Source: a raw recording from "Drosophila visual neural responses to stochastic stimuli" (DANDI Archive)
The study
The authors image neurons of the motion-detection circuit in the optic lobe of living fruit flies by two-photon microscopy during visual stimulation. They alter ion channel expression in single cell types to ask how the timing of inputs to the direction-selective T4 and T5 cells sets the speed tuning of motion detection.

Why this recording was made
It is one of many, from a female fly expressing the bacterial sodium channel NaChBac in Mi1, an excitatory input to T4; other recordings are from control flies. It was not chosen for what it shows. The single grey panel is fluorescence of the voltage indicator ArcLight in Mi1 (930 nm excitation), which dims slightly on depolarisation. There are 195 frames, each averaging 4 raw frames, about 0.31 s apart, from 0 to 59.69 s, based on the stated 13 Hz (the series header says 3 Hz, taken to be an error). Stimulus type and times in this clip are not stored. Scale is unknown; the view may be rotated or mirrored. Stored frames appear motion-corrected, so black margins and jumps can occur; bleaching is uncorrected. Averaging and 1 px smoothing hide fast changes, and voltage signals may be too small to see. Stripes or uniform flicker are probably stray stimulus light.

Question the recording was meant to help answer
How does Mi1 membrane voltage respond over time to visual stimuli when NaChBac is expressed, compared with controls?

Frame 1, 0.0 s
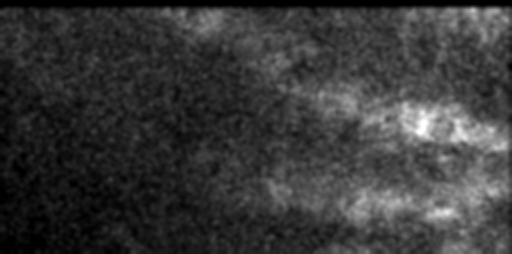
Mi1 neurons carry brightness-increment (ON) signals through the fly's medulla, with one cell in each retinotopic column. From other work, light hyperpolarises L1 and so reduces the glutamate it releases onto Mi1 in layers M1 and M5, and Mi1 depolarises; this sign change also needs GABA acting through Rdl, and Mi1 still responds when it alone loses the glutamate receptor GluClα (PMC6845231). Mi1 then releases acetylcholine onto T4 dendrites in layer M10, where its timing relative to other inputs helps make T4 direction selective. Mi1 normally signals with graded voltage. NaChBac adds a depolarisation-activated sodium current with slow inactivation, which could amplify or prolong these responses, and so shift T4's speed tuning; in Kenyon cells, however, it lowered excitability instead (PMC12487611).

The Mi1 membrane is concentrated in two roughly parallel ArcLight bands separated by a dimmer zone, as expected for a cell that branches in particular medulla layers (around M1, M5 and M9–10) joined by thin neurites. Fainter labelled membrane also reaches the field's edges beyond both bands. Which layers these are cannot be settled here. The patches within the stronger band are probably arbors of neighbouring columns. Both bands fade toward one side, probably where the arbors leave the focal plane or expression falls.

This frame gives only a starting level: ArcLight brightness also depends on expression and membrane density, so a bright patch is not necessarily a hyperpolarised one. Whether NaChBac has already changed resting voltage cannot be judged without controls.

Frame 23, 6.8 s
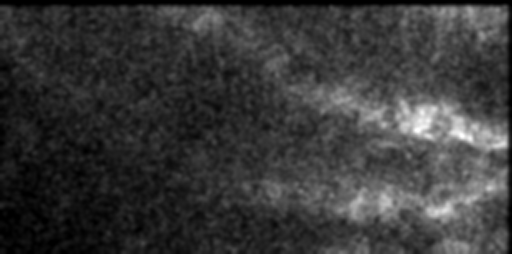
The Mi1 arbors show no voltage change that can be told apart from noise over these 6.8 s. Both ArcLight bands keep nearly the same brightness, varying by only 2–3% from frame to frame, with no lasting dimming of a whole band or of a single patch. This does not mean the cells are silent: graded responses to light typically change ArcLight by only a few percent and over fractions of a second, so averaging four raw frames would blunt them. Sodium current through NaChBac could stretch depolarisations to hundreds of milliseconds, but that too would need averaging over repeated, timed stimuli to detect.

The two brightest patches in the stronger band stay either side of a dimmer core throughout, so this pattern reflects where Mi1 membrane lies, probably clustered branches around unlabelled processes, rather than momentary activity. The weaker band looks thinner and more continuous near the edge in the last frame, but photon noise alone reshapes so faint a neurite this much. The widened black margin records a small sideways shift of the brain, not a new focal depth.

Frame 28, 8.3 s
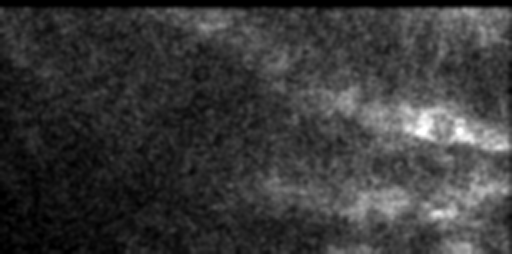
The Mi1 arbors again show no voltage response that stands out from frame-to-frame noise: neither ArcLight band dims and recovers as a whole. The clearest difference is in the weaker band, where the thin neurite running toward the edge breaks into a short bright patch and a more diffuse stretch. That neurite is sharp, blurred and patchy in turn within fractions of a second, and the dim core of the stronger band also blurs and then returns. Depolarisation should dim a neurite without changing its outline, so photon noise is a likelier cause than voltage or branch remodelling; changes of outline this small and this fast need no shift of focus. A rounded ArcLight profile at the field's edge beyond this band stands out at 8.3 s, where labelled membrane is cut off by the frame.

Where both bands belong to the same columns, a large, sustained NaChBac-driven depolarisation would probably dim them together, because Mi1 is a small cell in which slow voltage changes should spread well. No such shared dimming appears, but a change of a few percent could still be hidden.

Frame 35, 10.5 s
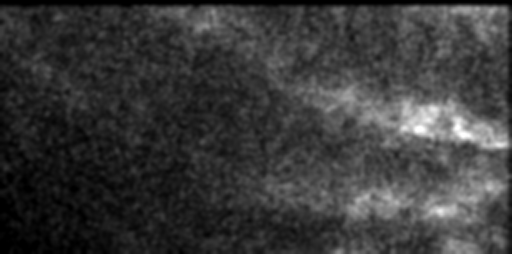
The Mi1 arbors hold steady over these 2.2 s, with no dimming shared by both bands and no patch that dims and recovers beyond the noise. In other cells ArcLight loses roughly a third of its fluorescence per 100 mV, so a plateau of tens of millivolts, which NaChBac can produce in some neurons, might show as a dip of around 10% if it lasted several frames and many columns shared it. None is evident, but smaller or shorter graded responses, or ones staggered between columns, remain possible.

The short bright patch in the weaker band stays in place in every frame. The last note leaned too far towards noise here: this is probably a real swelling or dense cluster of Mi1 branches, with only its outline varying. The dim core of the stronger band narrows at the end while its flanking arbors stay bright, which fits a slight focus shift or noise better than a voltage change.

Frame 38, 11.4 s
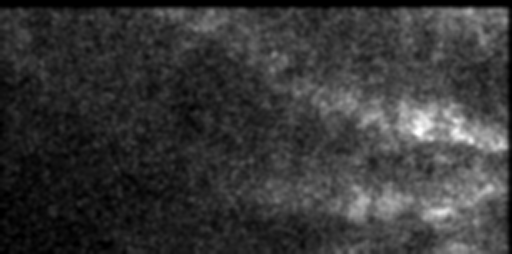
The Mi1 arbors show no resolvable voltage change over this 0.9 s. Both patches flanking the dim core of the stronger band persist, as does the short bright patch in the weaker band, while their fine texture reshuffles from frame to frame. The core is clear at 10.8 s and partly bridged by 11.4 s. Such back-and-forth changes in outline fit photon noise and slight tissue movement better than depolarisation, which should dim the membrane in place.

The thin neurite near the edge of the weaker band looks more continuous in some of these frames, which photon noise is enough to explain; real outgrowth would not be expected this quickly.

The patches flanking the core are both about 5% dimmer at 10.8 s and again at 11.4 s, and recover in between. Poorly labelled tissue crossed by the same scan lines dims by 2–3% in both frames while the weaker band holds its level, so much of this is probably a flicker in excitation or detected light along those lines rather than Mi1 depolarisation. A brief response prolonged by NaChBac might occupy only one or two of these averaged frames, and one frame cannot separate it from noise without stimulus timing or repeats.

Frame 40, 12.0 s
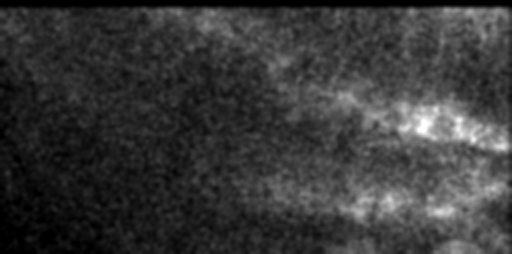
The Mi1 arbors still show no voltage change that can be separated from noise. The stronger band, slightly soft at 11.4 s, is crisp again at 11.7 s, with its dim core clearly bounded. A brief depolarisation could also dim and recover this fast, but the weaker band did not follow, and poorly labelled tissue in the stronger band's scan lines dimmed partly with it, so flicker along those lines plus photon noise is likelier.

In the weaker band, the short bright cluster stays in place while the oblique neurite beside it blurs into diffuse patches, again without shared dimming. A rounded ArcLight profile is still visible at the edge of the field beyond this band. It could be a Mi1 cell body, which would place medulla cortex on that side, or an arbor cut across in a further layer; a fuller view is needed to decide. Faint threads on the far side of the stronger band, easily seen at 11.7 s, run toward labelled membrane at the opposite edge of the field, and are probably thin Mi1 neurites crossing between layers.

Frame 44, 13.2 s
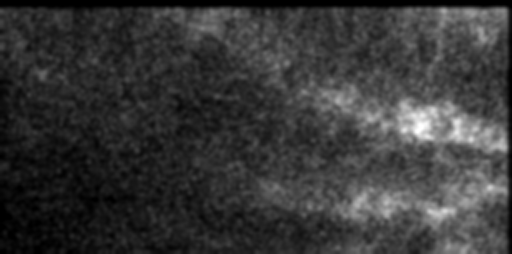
The Mi1 arbors again give no voltage change that can be separated from noise or movement. In the stronger band, the arbor patch nearer the edge sharpens into a slanting streak at 12.6–12.9 s, then softens by 13.2 s, when the short bright cluster in the weaker band is also a little fainter. A depolarisation shared across layers could do this, but the patch on the other side of the dim core stays bright and the outlines change as well, which photon noise explains better.

The thin thread on the far side of the stronger band is distinct again at 13.2 s. Its return in the same place supports a real Mi1 neurite running roughly across the layers, although its destination is out of view. A faint link between the two bands at 12.3 s does not persist, so it is weak evidence for a connecting neurite. The rounded profile at the field's edge fades and partly returns, leaving its identity open.

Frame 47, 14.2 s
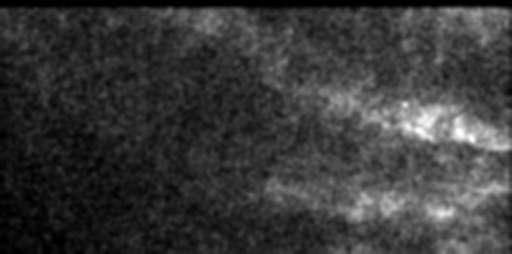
The Mi1 arbors again show no voltage change that can be told apart from noise or movement. The short bright cluster in the weaker band blurs at 13.5 s and is compact and bright again by 13.8 s, but the patches flanking the core of the stronger band stay bright throughout, so a depolarisation shared across layers is not supported. The side of the stronger band facing the weaker one becomes crisper at 13.8–14.2 s, while the band's edge-side margin shifts slightly, which fits movement and noise rather than altered ArcLight brightness in fixed membrane.

A small spot lies between the bands, just beyond the dim core. It is most distinct at 13.5–13.8 s, with fainter signal in about the same place in the other frames. This recurrence makes it likelier than the brief link at 12.3 s to be real membrane, probably a Mi1 neurite cut across as it passes between layers. Its brightening alone is not evidence of hyperpolarisation, because photon noise makes so small a spot flicker by this much.

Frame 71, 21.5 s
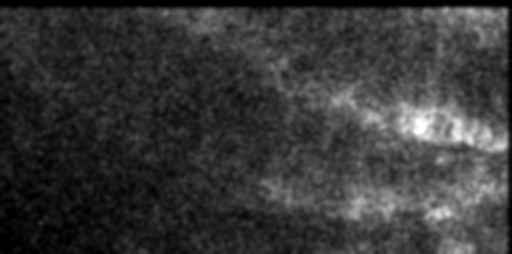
The Mi1 arbors hold a steady ArcLight level over these 7.3 s, with no lasting dimming shared by the two bands. This longer stretch argues against a large new NaChBac-driven plateau lasting seconds across many columns, and against strong bleaching. It cannot exclude small graded responses, or a plateau already present when recording began. At 15.4 s the short bright cluster and both arbors flanking the core are about 5% dimmer, which might suggest a brief response in both layers. Poorly labelled tissue in the stronger band's scan lines dims too, however, and the cluster alone is left faint, for one frame, so light flicker and photon noise remain likelier than depolarisation. The cluster is compact again by 16.6 s.

The small spot between the bands recurs in the same place, faint at 17.8 s and clear at 20.3–21.5 s, which strengthens the case for a Mi1 neurite cut across between layers. The dim core looks rounded at 17.8 and 20.3 s, then appears crossed by thin strands at 21.5 s. One frame cannot show these to be fine Mi1 branches, and noise is the simpler explanation; Mi1 membrane would not be expected to remodel this quickly.

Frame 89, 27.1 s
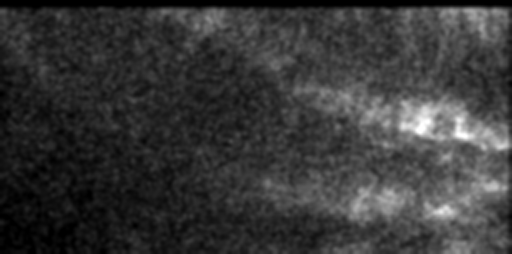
The Mi1 arbors hold their ArcLight level for another 5.6 s, with no dimming shared by both bands, so a large new depolarised plateau in many columns remains unlikely. Brief or few-percent graded responses could still pass unseen.

The edge-side patch beside the dim core and the neurite near the edge of the weaker band both look compact in some frames, such as 23.4 and 27.1 s, and more diffuse in others, such as 22.5 and 26.2 s. Hyperpolarisation could brighten both, but should not narrow their outlines. The two vary almost independently, as photon noise would make them, so neither a response shared by the layers nor a common shift of focus is needed.

The spot between the bands is lost at 23.4 s but returns in place by 25.2–27.1 s, as expected for a fixed neurite cut across and lying near the limit of detection. The strands crossing the core at 21.5 s do not keep their positions, and the core is well bounded again at 27.1 s, so they were probably noise.

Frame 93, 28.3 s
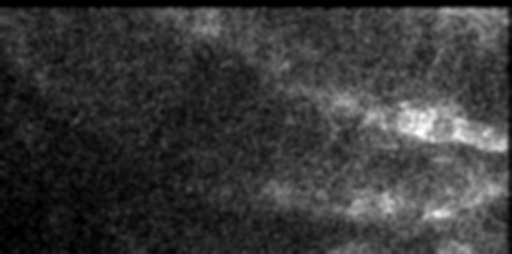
The Mi1 arbors show no dimming shared by both layers over this 1.2 s, so there is still no voltage response that can be separated from noise or movement. The short bright cluster in the weaker band spreads and fades at 27.4 s, then is compact again by 28.0–28.3 s. A depolarisation could dim it but should not broaden it, and the arbors flanking the dim core stay bright while it fades. The edge-side patch in turn is about 7% dimmer at 28.3 s, when the cluster and the patch across the core are both bright, so these are separate one-frame flickers rather than a response passing through the cells.

At 27.7 s the edge-side patch is sharp while the neurite in the weaker band is diffuse, again as independent photon noise would leave them.

The spot between the bands recurs in about the same place but stretches into a short dash at 28.3 s, too small a change to read as shape. The thin thread beyond the stronger band also returns, supporting a real process there.

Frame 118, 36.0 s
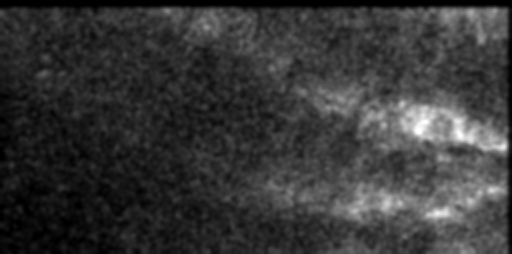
The Mi1 arbors show no lasting dimming of their own over these 7.7 s, so a large new NaChBac-driven plateau across many columns still looks unlikely. From about 33.5 to 36 s the picture as a whole is some 2–3% dimmer, but poorly labelled tissue far from the bands fades just as much, so this is a change in light or detection rather than in Mi1 voltage. The short bright cluster in the weaker band is diffuse at 29.5 s, bright at 30.8 s, softer by 34.8 s and compact again at 36.0 s, while the arbors on both sides of the dim core stay bright relative to their surroundings. These are local flickers near the noise limit, not a response spreading through the cells. On average, though, the cluster now runs a few percent below its level in the opening 10 s.

Beyond the stronger band, two faint threads run roughly parallel across the layers, clear at 29.5 s and faintly seen again in about the same places by 33.5–34.8 s. They are probably Mi1 neurites of neighbouring columns, which would fit one Mi1 per column, though the signal is weak.

The spot between the bands stays in place but is a small dot at 33.5 s, so it is best read simply as a neurite cut across.

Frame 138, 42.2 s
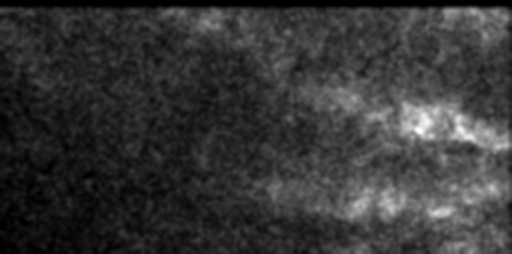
The Mi1 arbors pass another 6.2 s without a lasting dimming shared by both layers, so a large NaChBac-driven depolarisation across many columns still finds no support. The nearest candidate for a voltage change comes at the end: at 42.2 s the whole stronger band is about 7% below its average, the dimmest frame for it so far, and the weaker band is slightly lower too. Poorly labelled tissue crossed by the same scan lines loses about 4% in the same frame, so most of this drop probably comes from the light rather than from the cells.

The short bright cluster in the weaker band is fainter and uneven at 40.0 and 41.2 s. It looks compact again by 42.2 s but stays about 5% below its average, so its outline recovers and its brightness does not. As its width is unchanged, slow local bleaching, slight drift in depth, or a small lasting depolarisation in one column could each contribute.

The dim core is well bounded at 39.1 s and partly filled in other frames, while its flanks keep their positions, consistent with stable branches around unlabelled tissue. Farther from the edge, the weaker band separates into two patches at 42.2 s. These might be arbors of neighbouring columns, although the gap is not clear in every frame.

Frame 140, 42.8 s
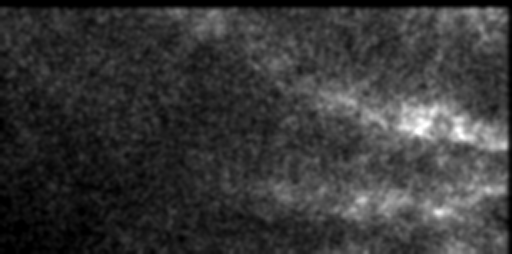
The Mi1 arbors stay slightly dim in both layers over this 0.6 s. The stronger band starts about 7% low at 42.2 s, is still 3% low at 42.5 s and back to its average at 42.8 s; the weaker band falls to about 4% below average at 42.5 and 42.8 s. Poorly labelled tissue was also dim at 42.2 s but has recovered by 42.5 s, so the later part of the dimming is more confined to Mi1 membrane. That is the direction depolarisation would push ArcLight. At ArcLight's 20–34% loss per 100 mV under two-photon light (PMC4242678), 3% would mean very roughly 10 mV. Slight movement in depth would dim all the arbors too, and flicker of a few percent is normal here, so this is only a weak candidate.

Within the weaker band, the two patches farther from the edge become fainter and the gap between them largely fills in, while by 42.8 s the neurite near the edge is a thinner, more continuous line and the stronger band's faint extension narrows to a streak. Mixed changes of outline such as these are as large as photon noise would give. The dim core now holds a small central dot, but one frame cannot show whether this is a fine branch or noise.

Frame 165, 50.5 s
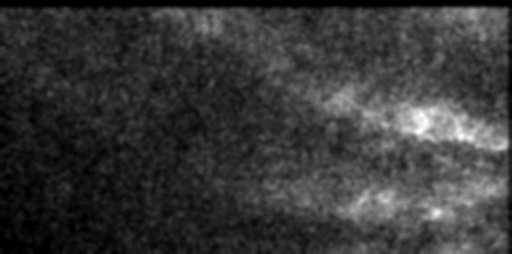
The Mi1 arbors carry a slight dimming on to about 43.7 s, then recover. Averaged over 42.5–43.7 s, the stronger band, the weaker band and the labelled membrane beyond the stronger band lie roughly 2–4% below their averages, while poorly labelled tissue elsewhere in the field is not dimmer. This is the best candidate so far for a depolarisation shared by the layers, and it lasts longer than one frame, as a response prolonged by NaChBac might. It is no proof: the brain shifts slightly at the same time, movement in depth would dim every arbor together, and no stimulus time is available. Both bands are near their usual level by about 47 s, so a large lasting plateau remains unsupported.

The short bright cluster in the weaker band is broad at 44.0–46.8 s, faintest at 48.0 s and compact again by 50.5 s. The dip at 48.0 s lasts one frame while the arbors flanking the dim core stay bright, so noise is likelier than voltage, but the cluster's average is about 6% below that of the first 10 s.

The dot inside the core at 42.8 s does not persist, so it was probably noise. The spot between the bands is distinct again in its usual place at 46.8 s, as expected for a fixed neurite. Two faint parallel threads reappear beyond the stronger band at 44.0 s, supporting neighbouring Mi1 neurites.

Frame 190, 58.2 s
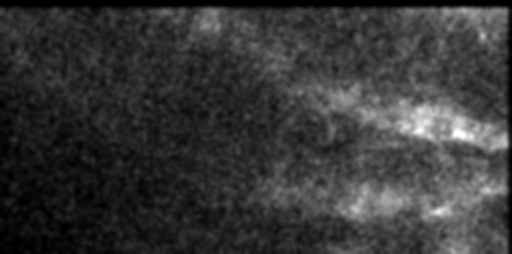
The Mi1 arbors reach 58.2 s without a lasting dimming shared by both layers, so a large new NaChBac-driven plateau across many columns remains unsupported. The strongest local candidate comes at 54.5–54.8 s, when the neurite near the edge of the weaker band is 11–13% below its average for two frames and its band about 6%, while the stronger band hardly changes. Part of the drop is shared with poorly labelled tissue in the same scan lines, leaving about 7–8% in the neurite; it is back by 55.1 s. A local depolarisation could do this, but noise and slight movement are likelier in so thin a process. At the end, the arbor patch on the side of the dim core away from the edge is about 5% dimmer at 58.2 s; poorly labelled tissue in its scan lines loses nearly as much, so this is light flicker rather than voltage.

The core itself is well bounded from 51.7 to 56.9 s, as expected for stable branches around unlabelled tissue. The spot between the bands returns in place at 54.2 s and fades by 56.9 s, and a thread beyond the stronger band is visible at 51.7–52.9 s, both fitting fixed neurites near the limit of detection. Any graded ON responses here would need stimulus-aligned averaging, and NaChBac's effect on them a comparison with controls.

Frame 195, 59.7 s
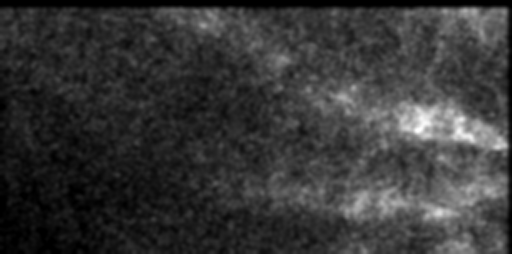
The Mi1 arbors end the recording without a dimming shared by both layers. The patch that looked soft at 58.2 s is near its average again by 58.5 s and stands out beside a well-bounded core at 59.1 s, when poorly labelled tissue in the same scan lines also brightens by about 5%, so the candidate was no larger than ordinary light flicker.

In the weaker band the short bright cluster flickers instead of fading steadily: it is 7% low at 58.8 s, 4% low at 59.1 s, 11% low at 59.4 s and close to its average at 59.7 s. The neurite near the edge is bright, not faint, at 59.1 s. Single-frame swings of this size, out of step between the two, fit photon noise and uneven light better than voltage, though a brief local response cannot be ruled out. The thread beyond the stronger band is seen in place and by 59.7 s can be traced almost to the band, which strengthens the case for a Mi1 neurite.

Over the minute, nothing suggests a large new NaChBac-driven plateau across many columns. The shared dimming of roughly 3% near 43 s is the only multi-layer candidate, and it is as easily explained by movement. Small graded responses, or an altered resting voltage, remain untested without stimulus-aligned averages and controls.

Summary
Mi1 neurons carry ON signals through the fly medulla, one cell per column. From other work, brightening hyperpolarises L1 and reduces its glutamate release; with GABAergic inhibition also needed (PMC6845231), Mi1 depolarises and releases acetylcholine onto T4. NaChBac adds a slowly inactivating sodium current that could enlarge or prolong this response, although in Kenyon cells it lowered excitability (PMC12487611). ArcLight dims on depolarisation.

From 0 to 59.7 s the Mi1 membrane kept the same layout: two bands, probably arbors in different medulla layers, with bright patches flanking a dim core in the stronger band and a short bright cluster in the weaker one. Most flicker has other causes: outlines varied no more than photon noise predicts, and band brightness varied by about 2% largely together with poorly labelled tissue in the same scan lines. The one dimming shared by both bands and by labelled membrane beyond the stronger band was roughly 2–4% at about 42.5–43.7 s, when poorly labelled tissue was not dimmer. It may be a small depolarisation, but slight movement in depth would look the same. The cluster also became about 7% dimmer over the minute without changing width, while the rest of its band changed little; local bleaching, drift or a slow voltage change could explain that. The stronger band faded by less than 1%, so general bleaching was slight.

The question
This movie does not answer the question. No Mi1 voltage response can be established, and without stimulus times neither its time course nor NaChBac's effect can be judged. The main constraint is negative: a new dimming of 8% or more shared by both bands, even for a frame or two, would have stood out, and none did. A plateau present from the start would be missed, as would most responses of 3% or less or ones lasting fractions of a second. The 43 s dip does not single out NaChBac: a control recording has a dip of 2.4% averaged over 1.5 s, and another control dims by more than 10% with shifts of the picture. Stimulus-aligned averages from the raw frames, compared with control Mi1 cells, are needed.

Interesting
1. The dim core stays between the same bright arbors throughout. Mi1 branches may surround unlabelled processes, or the core may be a gap between columns. The core is fairly certain, its identity is not. Co-labelling L1 or T4 in a volume stack would test this.

2. Two thin, roughly parallel threads beyond the stronger band are present throughout when frames are averaged, and lead toward further labelled membrane at the field's edge; one can be traced almost to the band. They are probably Mi1 neurites of neighbouring columns linking arbor layers, as similar threads do in control recordings. Confidence is good for real neurites, moderate for another arbor layer rather than cell bodies. Sparse labelling and tracing through depth would settle both.

3. The stronger band's faint extension carries patches that keep their places from 0.0 to 59.7 s. They could be arbors of successive columns, weakly labelled or out of focus. Confidence is low. Single-cell labelling, or mapping each patch's receptive field, would show whether they belong to neighbouring columns.

